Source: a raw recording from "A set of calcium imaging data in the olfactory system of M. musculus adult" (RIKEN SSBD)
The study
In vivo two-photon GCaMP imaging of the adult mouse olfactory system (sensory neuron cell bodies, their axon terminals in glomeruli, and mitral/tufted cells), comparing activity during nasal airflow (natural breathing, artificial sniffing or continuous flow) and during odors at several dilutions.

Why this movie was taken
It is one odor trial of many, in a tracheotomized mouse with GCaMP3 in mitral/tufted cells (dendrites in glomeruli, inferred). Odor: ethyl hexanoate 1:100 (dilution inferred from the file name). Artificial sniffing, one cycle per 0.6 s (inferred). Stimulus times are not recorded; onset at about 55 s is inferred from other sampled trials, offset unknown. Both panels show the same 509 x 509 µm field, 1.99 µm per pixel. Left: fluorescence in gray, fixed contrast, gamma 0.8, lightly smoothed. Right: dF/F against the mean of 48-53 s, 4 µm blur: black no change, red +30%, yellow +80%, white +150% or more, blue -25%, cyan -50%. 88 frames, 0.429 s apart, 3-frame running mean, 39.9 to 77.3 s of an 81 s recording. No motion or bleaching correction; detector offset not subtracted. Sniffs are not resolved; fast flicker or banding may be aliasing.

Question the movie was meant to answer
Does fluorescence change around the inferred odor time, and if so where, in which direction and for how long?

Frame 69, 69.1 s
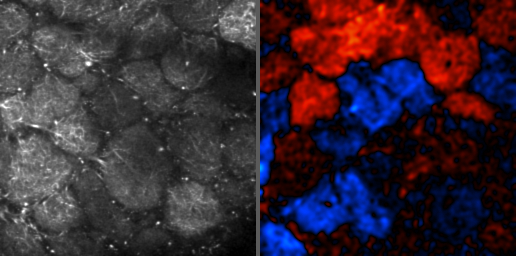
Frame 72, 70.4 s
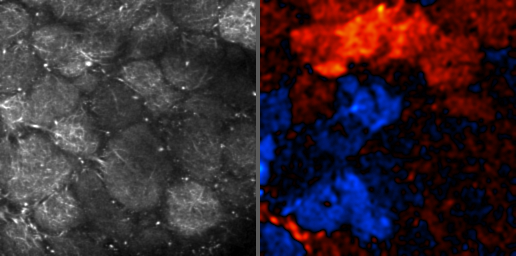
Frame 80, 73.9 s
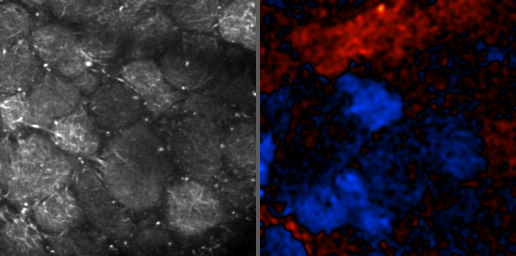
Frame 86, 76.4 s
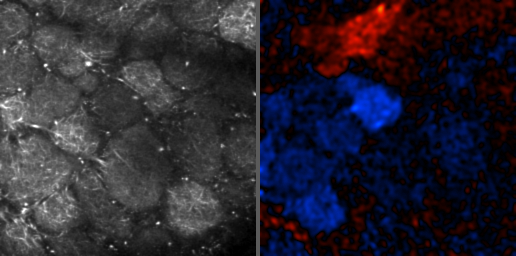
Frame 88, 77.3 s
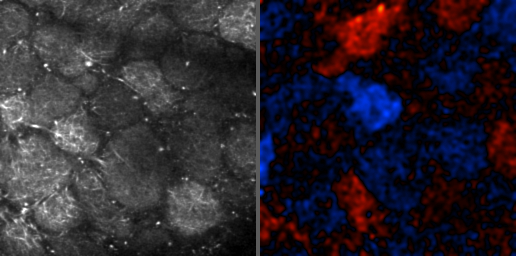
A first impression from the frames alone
After-suppression persists to the end in an excited glomerulus, and a fainter dip covers the strongest responder's own site. Frames: the glomerulus above the central one holds near -16% from about 69 s to 77.3 s. A separate small lobe below reference sits where the smallest responder had reached about 140%, a link the notes do not make. The central glomerulus, excited longer and strongly, stays far closer to baseline. The notes report that the main dip repeats and that repeats restart near the same resting level. Inference: undershoot is not simply set by response size or duration; receptor-specific depression, pump-driven hyperpolarization or local inhibition could give a glomerulus-specific memory of seconds to tens of seconds.

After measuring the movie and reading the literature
Smell-activated glomerulus stays dim after odor ends
In three of three repeats in one mouse, one nerve-fibre cluster in the smell centre that an odor had excited then dropped below its resting brightness for at least nine seconds and lost most of its sniff-like rhythm, while the strongly excited cluster beside it returned almost to rest.

What could not be tested comes first: there is no second odor pulse, no calcium-insensitive channel, no sensory-axon recording and no sniff trace. The cause is untested, and everything below comes from one field in one animal, three trials.

Glomeruli in the mouse olfactory bulb are active even in clean air, because airflow drives sensory neurons (established knowledge). The question was whether an excited glomerulus stays below rest after ethyl hexanoate.

It does. The glomerulus above the large central one rises 55-70%, crosses baseline near 68 s and sits at -12 to -18% at 74-77 s, with 20 of 20 frames below its pre-odor minimum in 3 of 3 trials. The strongest responder, a small neighbour, ends near -11%, also 20 of 20 frames in 3 of 3. The central glomerulus, which exceeded 90%, ends at only -2 to -3%. It was not excited longer, as the finding says; it decays about 2 s later.

Rendering is unlikely to have made this. Both panels show it and the ROI can be moved by 4 px. The 3-frame mean treats all frames alike, so it shrinks the sniff alias but cannot remove it in one glomerulus only. The excerpt ends at 77.3 s, so full duration is unknown. A shares a slow decline with C, but A minus C stays at -10 to -14%. Lateral drift is below half a pixel; axial shift cannot be measured, and two puncta beside A do fade.

A 0.6 s sniff sampled every 0.429 s must alias to 0.664 Hz. In A this ripple falls by 51-73%, below every pre-odor window in 3 of 3 trials and both panels. Dimming of 12-17% cannot do this. Eight other glomeruli never fall, and a ninth (ML) falls slightly in one trial. The simplest reading is that sniff-driven activity is suppressed in A (inference).

This does not generalize. LL loses only 23-30%, the left-edge and corner sites fall in 2 of 3 trials, S in 1 of 3 and LC in 0 of 3. So sniff-rhythm loss is clear for one glomerulus, partial in a second. Over ten excited glomeruli neither response size (rho -0.43, p 0.21) nor baseline ripple (rho 0.08) predicts the dip. The A-C contrast shows that size alone does not set it; the first reader's memory mechanisms remain open.

The likely source, Iwata et al. 2017, could not be opened. The nearest opened paper, PMC4585128, reports glomerular habituation lasting minutes and blames sensory neurons, but tests odor pulses. What is left as new is a lasting dip with loss of clean-air rhythm in one excited glomerulus. A direct check is fast strip imaging of A after odor with sensory-axon calcium: if peripheral adaptation is right, axon sniff locking should fall there too; if bulbar inhibition is right, it should persist.

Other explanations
1. Focus or motion: for, no correction applied, and two puncta beside A fade. Against, lateral drift at most 0.4 px, most other puncta keep contrast, dip edges follow glomeruli, 3/3 trials. Axial shift was not measurable directly. About 5%.
2. Bleaching or slow global decline: for, A and C share a slope of about -0.2 to -0.4 %/s, and A's starting grey level differs between movies by up to 8% (0.185, 0.170, 0.180). Against, A minus C stays at -14/-10/-13%, 20/20 frames below pre-minimum in 3/3. About 2%.
3. Hemodynamic shading: against, C beside A is spared and the alias falls far more than brightness. About 5%.
4. Baseline window effect: against, A at 40-47 s is +0.5 to +2.2%. About 1%.
5. S dip is spill from A: for, the trough between lobes is shallow (-9.5% against -13.6 and -15%). Against, ROI edges 37 um apart, pixels above, left and below S between -3.3 and +6.9%. About 10%.
6. Floor effect (C has no ongoing activity to lose): for, C ripple 0.13-0.27% is at its floor. Against as a general rule, over 10 excited glomeruli dip and ripple are unrelated (rho 0.08, p 0.83). About 50% for C alone.

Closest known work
Nearest opened: PMC4585128 (passages read). GCaMP2 glomeruli give weaker responses to odor pulses for minutes after 30 s of odor (70% of control at 1 min, not different from baseline at 6 min), attributed to sensory neuron adaptation. Same: after-odor history in mitral/tufted glomeruli. Differs: tests odor pulses; the passages read do not describe resting fluorescence below baseline or loss of sniff rhythm. Left as new: a lasting dip with loss of the clean-air sniff alias in one excited glomerulus, beside a stronger responder that is spared.
PMC7378796 (passages read): sniff-locked GCaMP signals in mitral/tufted cells; no after-odor loss in those passages.
PMC6597857 (passages read): inhalation-linked suppression whose detection depends on baseline activity; not after odor.
PMC3610170 (passages read): apparent offset responses from sniff bursts; here sniffing is artificial (inferred).
PMC3578271 (passages read): OFF and inhibited juxtaglomerular neurons; other cells.
PMC6397952 (passages read): concentration-change coding on single-sniff scale; much shorter.
PMC4672005 (passages read): mitral/tufted adaptation; cites Patterson et al. 2013, PMC3761593 (odor afterimage), which could not be opened and could be closer.
PMC4219419, PMC5719977, PMC11908152: word search only, no match. PMC8127944, PMC7335155: passages read, nothing on after-odor dips.
That mitral/tufted cells can be inhibited after an odor is established knowledge.

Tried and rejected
Response size as predictor of dip: rho -0.43, p 0.21, n = 10 excited glomeruli; inconclusive, with a sign that leans toward larger responders dipping more, against my reading.
Sniff ripple as predictor of dip: rho 0.08, p 0.83; rejected as a general rule.
Sniff-rhythm loss as a rule for all dimming sites: not supported. A 3/3 and LL 3/3 movies (LL only 23-30%), left edge 2/3, corner 2/3, S 1/3, LC 0/3, R 1/3.
Sniff-rhythm stable in all undimmed sites: one exception, ML in movie 2 (2.58 against a pre minimum of 2.64).
LC quiet trough at 69-73 s: ripple not separable from noise before odor; descriptive only.

